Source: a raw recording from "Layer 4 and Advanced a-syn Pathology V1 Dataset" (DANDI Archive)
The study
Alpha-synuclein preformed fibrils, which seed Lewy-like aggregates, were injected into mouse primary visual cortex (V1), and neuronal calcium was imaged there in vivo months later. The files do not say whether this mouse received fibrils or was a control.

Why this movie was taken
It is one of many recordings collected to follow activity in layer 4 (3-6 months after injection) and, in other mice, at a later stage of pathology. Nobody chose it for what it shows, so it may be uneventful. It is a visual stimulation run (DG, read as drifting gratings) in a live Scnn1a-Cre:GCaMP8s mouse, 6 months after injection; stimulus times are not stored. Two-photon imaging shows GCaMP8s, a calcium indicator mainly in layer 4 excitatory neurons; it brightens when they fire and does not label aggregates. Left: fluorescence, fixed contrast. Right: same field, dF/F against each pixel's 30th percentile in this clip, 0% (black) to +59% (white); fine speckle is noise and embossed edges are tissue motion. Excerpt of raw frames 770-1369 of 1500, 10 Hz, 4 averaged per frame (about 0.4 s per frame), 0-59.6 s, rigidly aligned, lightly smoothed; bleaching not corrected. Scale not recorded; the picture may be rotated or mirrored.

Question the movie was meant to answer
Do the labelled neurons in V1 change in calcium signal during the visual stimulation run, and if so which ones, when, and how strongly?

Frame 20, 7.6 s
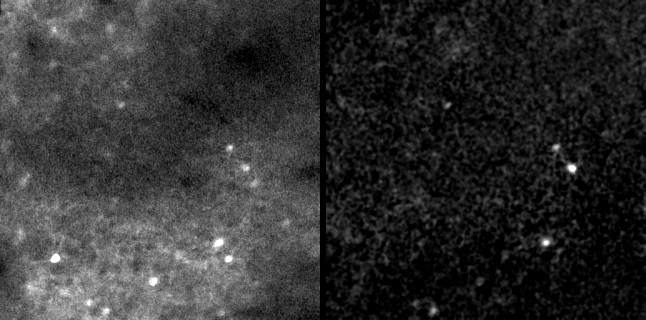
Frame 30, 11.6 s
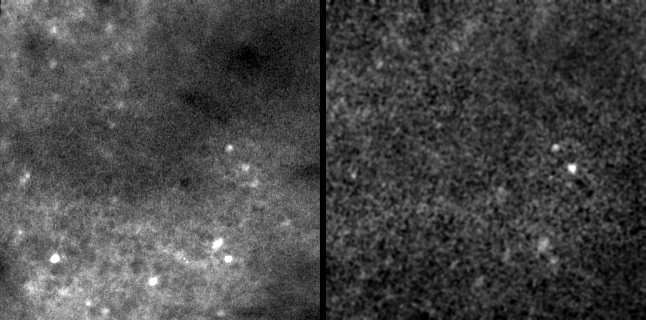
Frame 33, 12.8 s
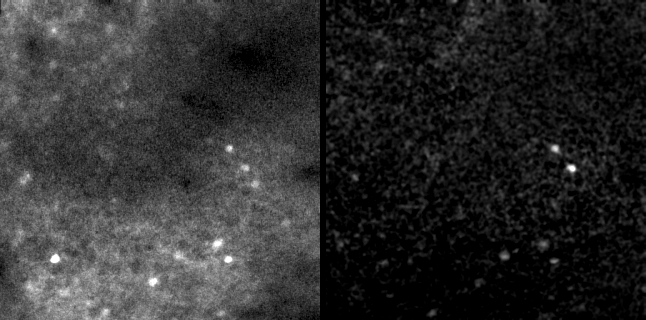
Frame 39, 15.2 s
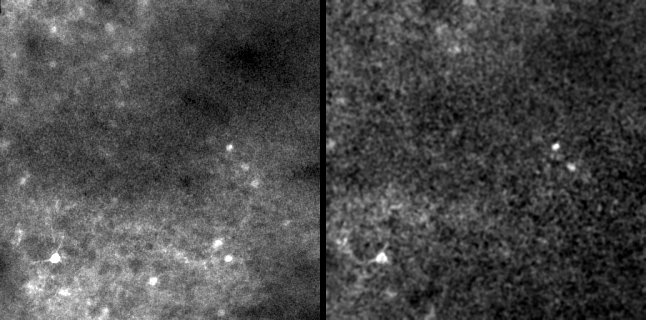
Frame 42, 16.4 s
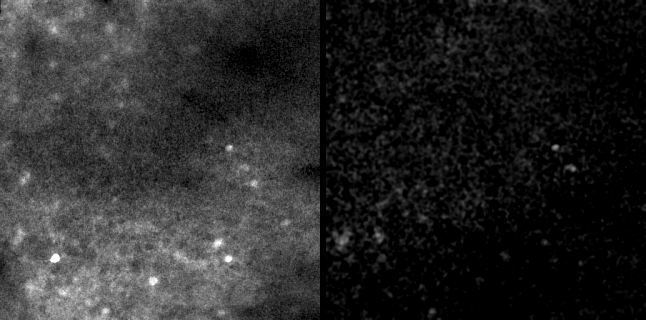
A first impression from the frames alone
Several neurons seem to repeat their events about 32 s apart, in the same order. Seen: the cell left of the lower cluster flares at 3.6-4.0 s and again at 36.0-36.4 s. A bottom-edge soma at the same place is raised at 4.8 s and 36.4 s. The cluster's upper-left cell follows at 7.6-8.4 s and again at 40.0-41.2 s. That cell's 20 and 24 s signals have weak possible counterparts at 51.2 and 56.8 s. The left-margin cell flares at 26.8-27.2 s and near 58.4-58.8 s, and its faint spot at 11.6-12.8 s precedes its large event at 42.4-44.4 s by a similar interval. Inference: with the 4 s neuropil rhythm, 32 s equals eight slots, as a fixed-order set of eight gratings would give. The hidden stimulus schedule, and coarse tuning, might then be recoverable from the somata. Against it: the right-of-centre pair and lower-left neuron do not repeat, the cluster's 12.0 s flare has no clear counterpart near 44 s, and the matches were chosen after the fact from few events.

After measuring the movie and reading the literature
Visual cortex activity patterns may recur after 32 seconds
A few neurons in this recording flare again about 32 s later, which alone could be chance, but pooled recordings from the same dataset show activity patterns returning after eight 4-second steps, as a fixed repeating set of eight moving-stripe stimuli would produce.

First, the limits. No stimulus log, full recording or blank-screen run was available, so the cause is untested. In this clip, the cell matches alone do not survive selection, and neither other run of the same mouse shows the effect on its own.

Cells in visual cortex fire to stripes moving in particular directions. If directions come in a fixed order, a tuned cell should fire again one cycle later. The first reader suspected a 32-s cycle.

In this clip the four named cells give six event pairs 32 s apart, three from one cell; eight other cells give none. Random event times give 1.8 pairs on average (p=0.009 at 32 s), but p=0.18 if any lag is allowed and p=0.10 for the best four cells. The margin cell's largest event has no clear partner. The population effect is p=0.020 with the named cells and 0.20 without; with field patches it is p=0.0097, weakening without those cells (z=1.2).

The stronger evidence is pooled. I cut each film into 4-s trials and compared the spatial pattern with that n trials later. Over the five other movies, similarity is in excess at eight steps (z=5.0), not seven or nine (exact p about 5e-5). It survives filter changes and disappears when trials are shuffled first. Singly, 3 of 5 are significant, one in each of three other mice (p=0.0005, 0.0002, 0.032); the two other runs of this mouse are not (p=0.126, 0.38). After regressing frame brightness and image noise, mouse 1998 drops out (p=0.25) while 1159 and 1160 hold.

Could processing have made it? Averaging four frames and excerpting do not create an eight-step recurrence, and no duplicated frames were found at the spacings checked (1, 10 and 80 frames). Clips start at different raw frames. Image noise has a 10-frame period in four of six movies, mostly tracking brightness; it could feed a 4-s comb but not an eight-step one. The excerpt does limit us to under two cycles. A 12-s similarity was a filter artefact. One movie has correlated trial motion (0.53), though motion was regressed.

The best reading is eight gratings in fixed order at 4-s spacing (60%). Seen: pooled recurrence at eight trials. Inferred: gratings, their number and strict order. A longer, partly repeating sequence remains possible.

Biologically this is ordinary. The nearest paper opened presents twelve directions in order (PMC8397766); neuropil is known to follow gratings more reliably than somata (PMC5519560). What is left is a likely schedule for these runs. It says nothing about synuclein, since treatment is unknown.

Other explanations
1. Chance, with matches chosen afterwards. Main-clip cells: selection-corrected p=0.10-0.18, so about 50%. Pooled movies: lag fixed in advance by the first reader, p about 5e-5, so about 15%.
2. Randomised blocks of eight. Fits uneven pairs; should give a broad hump over lags, not a peak at 8 with dips at 7 and 9 (inference). About 10%.
3. Longer or partly repeating fixed sequence. Not excluded: each clip shows under two cycles. About 15%.
4. Motion, codec, averaging or light leak. Shifts at most 0.71 px and motion regressed; low-motion pairs keep lag 8 above 7 and 9 in 5 of 6, not in mouse 1151's other 6-month run; but mouse 1160's trial motion correlates 0.53 at lag 8. Fine image noise has a 10-frame period in 4 of 6 movies; it mostly follows brightness (r 0.60-0.93), with leftover 10-frame power at p 0.02-0.08. That can make a 4-s comb, but not by itself an eight-step one. Full-field light leak may add to the neuropil peak. About 7%.
5. Similarity at 12 s: z 6.3 becomes -0.7 with a 75-frame detrend, so it is a filter artefact.

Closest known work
Nearest: PMC8397766 (opened), two-photon imaging of mouse V1 with 'all 12 grating directions presented in order', 2 s plus 4 s gray, 8 repeats. Same: fixed-order gratings and repeatable responses. Differs: 12 directions and a 72-s cycle, known protocol, no synuclein. What is left as new is only the apparent 8-step, 4-s schedule of this dataset, read without a log.
PMC5519560 (opened): neuropil follows gratings more reliably than somata. Differs: six conditions in pseudo-random order, layer 2/3, known protocol.
PMC8643497 (opened, a check, passages only): cortical imaging after striatal alpha-synuclein seeding; no 32-s recurrence in the passages read.

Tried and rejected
- Per-cell circular shift as null (the reader's proposal): leaves a cell's own lag correlation nearly unchanged; trial-order permutation used instead.
- ROI lag-32 similarity: main p=0.03; others 0.044, 0.07, 0.18, 0.42, 0.99. ROI contrast p: main 0.020; others 0.020, 0.042, 0.13, 0.14, 0.72.
- Trial-binned ROI test: lag-8 z changes with phase and response measure; all-six pooled 0.3 to 3.5.
- Lag-3 (12 s) similarity: filter artefact.
- Cross-movie alignment of trial similarity: inconsistent.
- Half-trial-shifted window: pooled z only 2.1.
- Offset dependence: per-movie lag-8 z ranges 0.1-2.4 (main), -0.1-0.6, -0.9-1.6, -0.5-3.5, 1.1-4.3, -0.3-2.2. Offset was chosen by shared trial response, not by lag 8.
- Framewise with mean trial removed: 32 s exceeds 28 and 36 s in 5 of 6 movies, not in mouse 1151's other 6-month run.
- Event-time randomisation: not significant once lag or cells are free.
- Positive control: injection in 10-20% of ROIs gives z -0.2 to 2.8, in 40% 3.7-4.8, so the ROI test misses sparse tuning. The patch test, on which the pooled result rests, had no injected positive control.

